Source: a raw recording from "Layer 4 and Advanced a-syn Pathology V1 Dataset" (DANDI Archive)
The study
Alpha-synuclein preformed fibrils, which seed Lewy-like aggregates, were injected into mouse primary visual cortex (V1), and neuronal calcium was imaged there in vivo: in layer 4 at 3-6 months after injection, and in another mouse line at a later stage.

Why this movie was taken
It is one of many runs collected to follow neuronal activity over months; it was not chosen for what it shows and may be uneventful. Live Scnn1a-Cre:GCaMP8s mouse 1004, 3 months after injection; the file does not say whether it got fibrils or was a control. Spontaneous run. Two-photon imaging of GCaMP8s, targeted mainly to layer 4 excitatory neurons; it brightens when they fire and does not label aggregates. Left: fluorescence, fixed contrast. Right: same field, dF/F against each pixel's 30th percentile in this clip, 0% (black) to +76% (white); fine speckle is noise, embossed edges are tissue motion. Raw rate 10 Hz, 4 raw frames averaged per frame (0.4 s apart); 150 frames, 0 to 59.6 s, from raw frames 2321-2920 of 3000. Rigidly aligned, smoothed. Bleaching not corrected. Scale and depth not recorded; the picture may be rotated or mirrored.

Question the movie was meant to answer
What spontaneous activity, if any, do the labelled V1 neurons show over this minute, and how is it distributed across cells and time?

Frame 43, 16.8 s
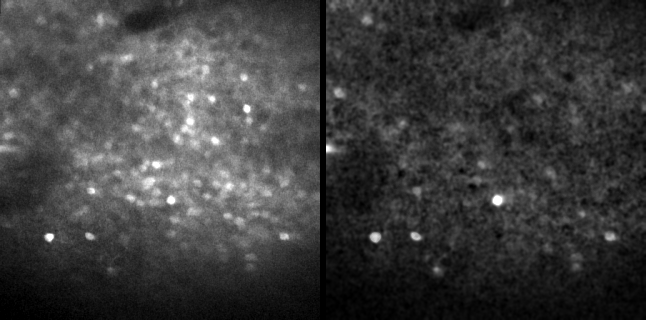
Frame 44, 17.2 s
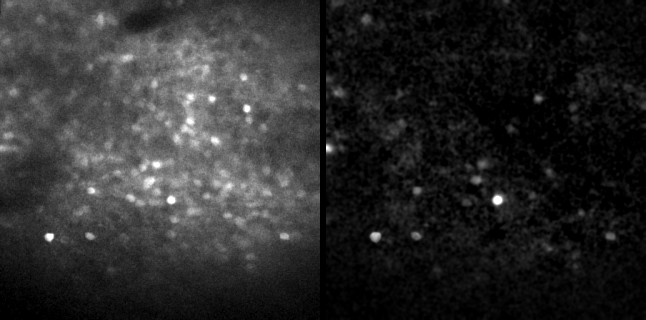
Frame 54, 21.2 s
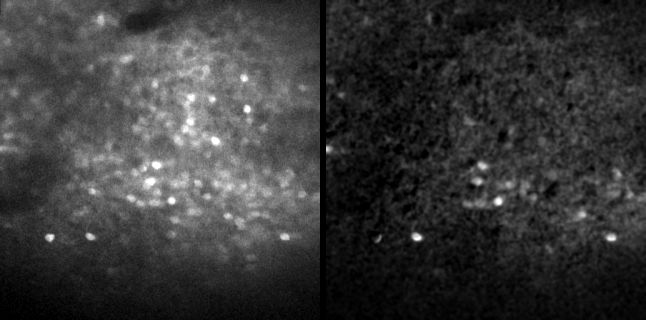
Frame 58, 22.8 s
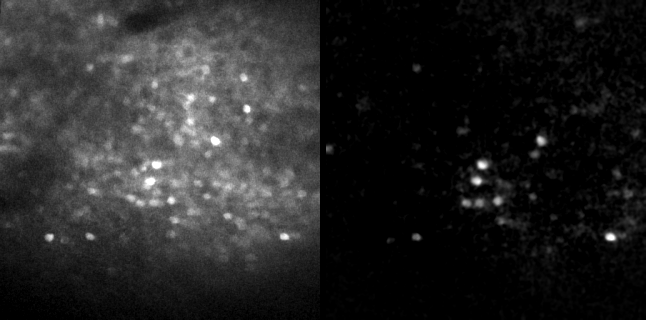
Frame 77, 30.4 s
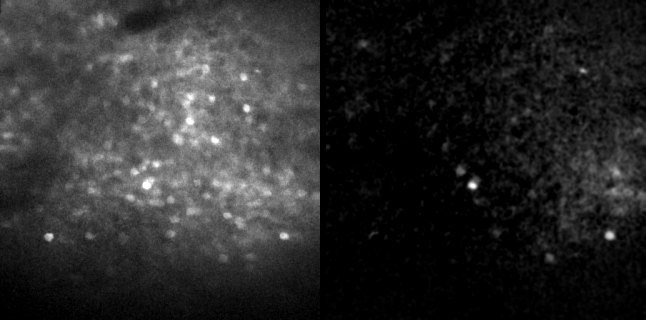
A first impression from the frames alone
A bright neuron appears to change in the opposite direction to the diffuse signal. Seen in frames: at what seems to be the same soma, dF/F is a dark pit during lifts near 11.6, 16.8, 22.0, 32.0 and 42.4 s, but the soma is weakly bright against little background near 38.8, 45.2-47.6 and 56.0 s. The order alternates (dark 32.0, lit 38.8, dark 42.4, lit 45.2), so simple drift explains it poorly. Inference: it may be suppressed during population activation and active in quiet periods. The strongest rival is axial motion, which would dim a sharp bright cell as the background changes; the bright cell just below it also switches between a pit and a crescent-shaped rim. Identity between frames was judged by eye.

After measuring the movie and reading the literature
Brain cell only looked opposite to its surroundings
A bright neuron seemed to dim whenever the surrounding tissue glow rose, but its measured brightness rises with the glow; percentage display makes it look dark then, and its own slow, unrelated brightening makes it look lit at other times.

What could not be tested comes first: there is no depth reference, calcium-insensitive channel, behaviour or injection status, and this is one cell in one minute, not re-found elsewhere.

The cell is the upper of two bright somata at upper right, fixed within 0.65 px. In the percentage panel it truly is a pit at frames 30, 43, 56, 81 and 107 and a faint spot at 98, 114, 120 and 141.

It does not move against its surroundings. With the display gamma and offset undone, soma and surround rise together (r = +0.58; +0.73 in never-saturated pixels; 12 of 12 windows positive). With the surround fully subtracted no negative relation remains (r = +0.09). The test detects synthetic suppression of 0.3 unit per unit, but not 0.1.

The dark half is largely division. The soma gains about as many units as its surround but starts 2.2 times brighter, so a static soma would be a pit in all 50 highest-surround frames; the real one is in 41. The static model predicts about half to three quarters of four pits and too deep a pit at 107.

The lit half is not division. A static soma would sit near or below baseline at all four lit frames (+1.5 to -3.7%); the real one is 3.4-16.3% above. The cell has its own slow change: excess about 316 units at first, 261-274 in frames 31-105, 306-317 after. In the low stretch 24 of 25 high-surround frames are pits and 2 of 22 low-surround frames are lit; outside it, 17 of 25 and 20 of 28. The slow change accounts for more of the contrast (61% shared variance) than the static model (31%). Together they make the alternation without being locked to each other.

Against my reading: excess is low at 4 of 5 pits, spot width varies with surround (0.44), and axial motion could contribute, including to the slow change. Whether that change is calcium or focus is untested.

Percentage contrast against the surround with positive raw correlation occurs in 77 of 113 cells here, and not in the other 36. No main-movie cell has a negative raw correlation; across the five other movies 3 of 609 do, none significant.

Processing: the percentile baseline and zero clipping produce the pits and hide the falling surround. Averaging four frames could hide suppression shorter than 0.4 s. The clip is 600 of 3000 frames, and the excerpt and the choice of nine stills favour an apparent alternation.

No source paper was found. Additive neuropil mixing is described in PMC5823956. Nothing new remains.

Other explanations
(1) Suppression in population activity, active in quiet. For: excess low at 4 of 5 pits, deeper than static there; excess high at lit frames. Against: excess r +0.09 over 150 frames, +0.11 in 29-97, +0.07 in 29-141, +0.13 to +0.18 detrended; frames 1 and 118 lit during lifts. Suppression of 0.3 or more excluded, weaker not. About 0.03.
(2) Axial or lateral motion. For: blur in rec_16238757 gives 40 of 103 cells negative, 0 of 103 once blurred frames are dropped, so motion can do this; embossed edges near frames 29-30 and the crescent on the lower cell; excess weakly tracks displacement (0.21) and spot width tracks surround (0.44). Against: excess vs 51 other quiet cells 0.04, vs width 0.08, vs sharpness/brightness 0.01 (raw sharpness 0.23). No z reference, so open; about 0.15 for some contribution, including to the slow change.
(3) Saturation hiding rises: 8-9% of soma values clipped, but never-saturated pixels correlate more positively. Rejected as the cause.
(4) Multiplicative lift (laser power). Against for this cell: slope 1.15, not 2.2. But 36 of 113 cells rise proportionally at least as much as their surround, so a purely additive lift is not general.

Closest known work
Nearest opened: PMC5823956 (FISSA, passages): same, somatic signals mix additively with out-of-focus neuropil and subtraction can give false negative transients; differs, trace extraction rather than percentage maps. PMC7815594 (passages): same, reality of dips below baseline; inhibition of tonically active neurons can cause them; differs, no surround-locked dip here. PMC8643497 (passages): fibril-seeded mice, two-photon imaging, neuropil-corrected, raised activity and synchrony; differs, layer 2/3 somatosensory cortex, 9 months. PMC6557841 (not opened, abstract opening): cell-type-specific network coupling in mouse V1. Nothing is left as new.

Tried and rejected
My first draft said clipping of the surround alone left the soma lit; a check contradicts this and it is withdrawn. Saturation, displacement, width, sharpness, detrending, sub-windows gave no anti-correlation. Pit strength scaling with baseline contrast alone is weak: Spearman -0.22 main (p 0.02), -0.24 rec_16238902 (p 0.003), not significant in 4 others. Excess significantly negative (p < 0.05, uncorrected) in 2 of 113 main cells and 18 of 609 elsewhere, at or below chance, though one rec_16239102 cell reaches r -0.48. "Slope below proportional" (77 of 113) is the same fact as the percentage contrast, not independent support. Re-finding the cell: fields look different, not pursued.

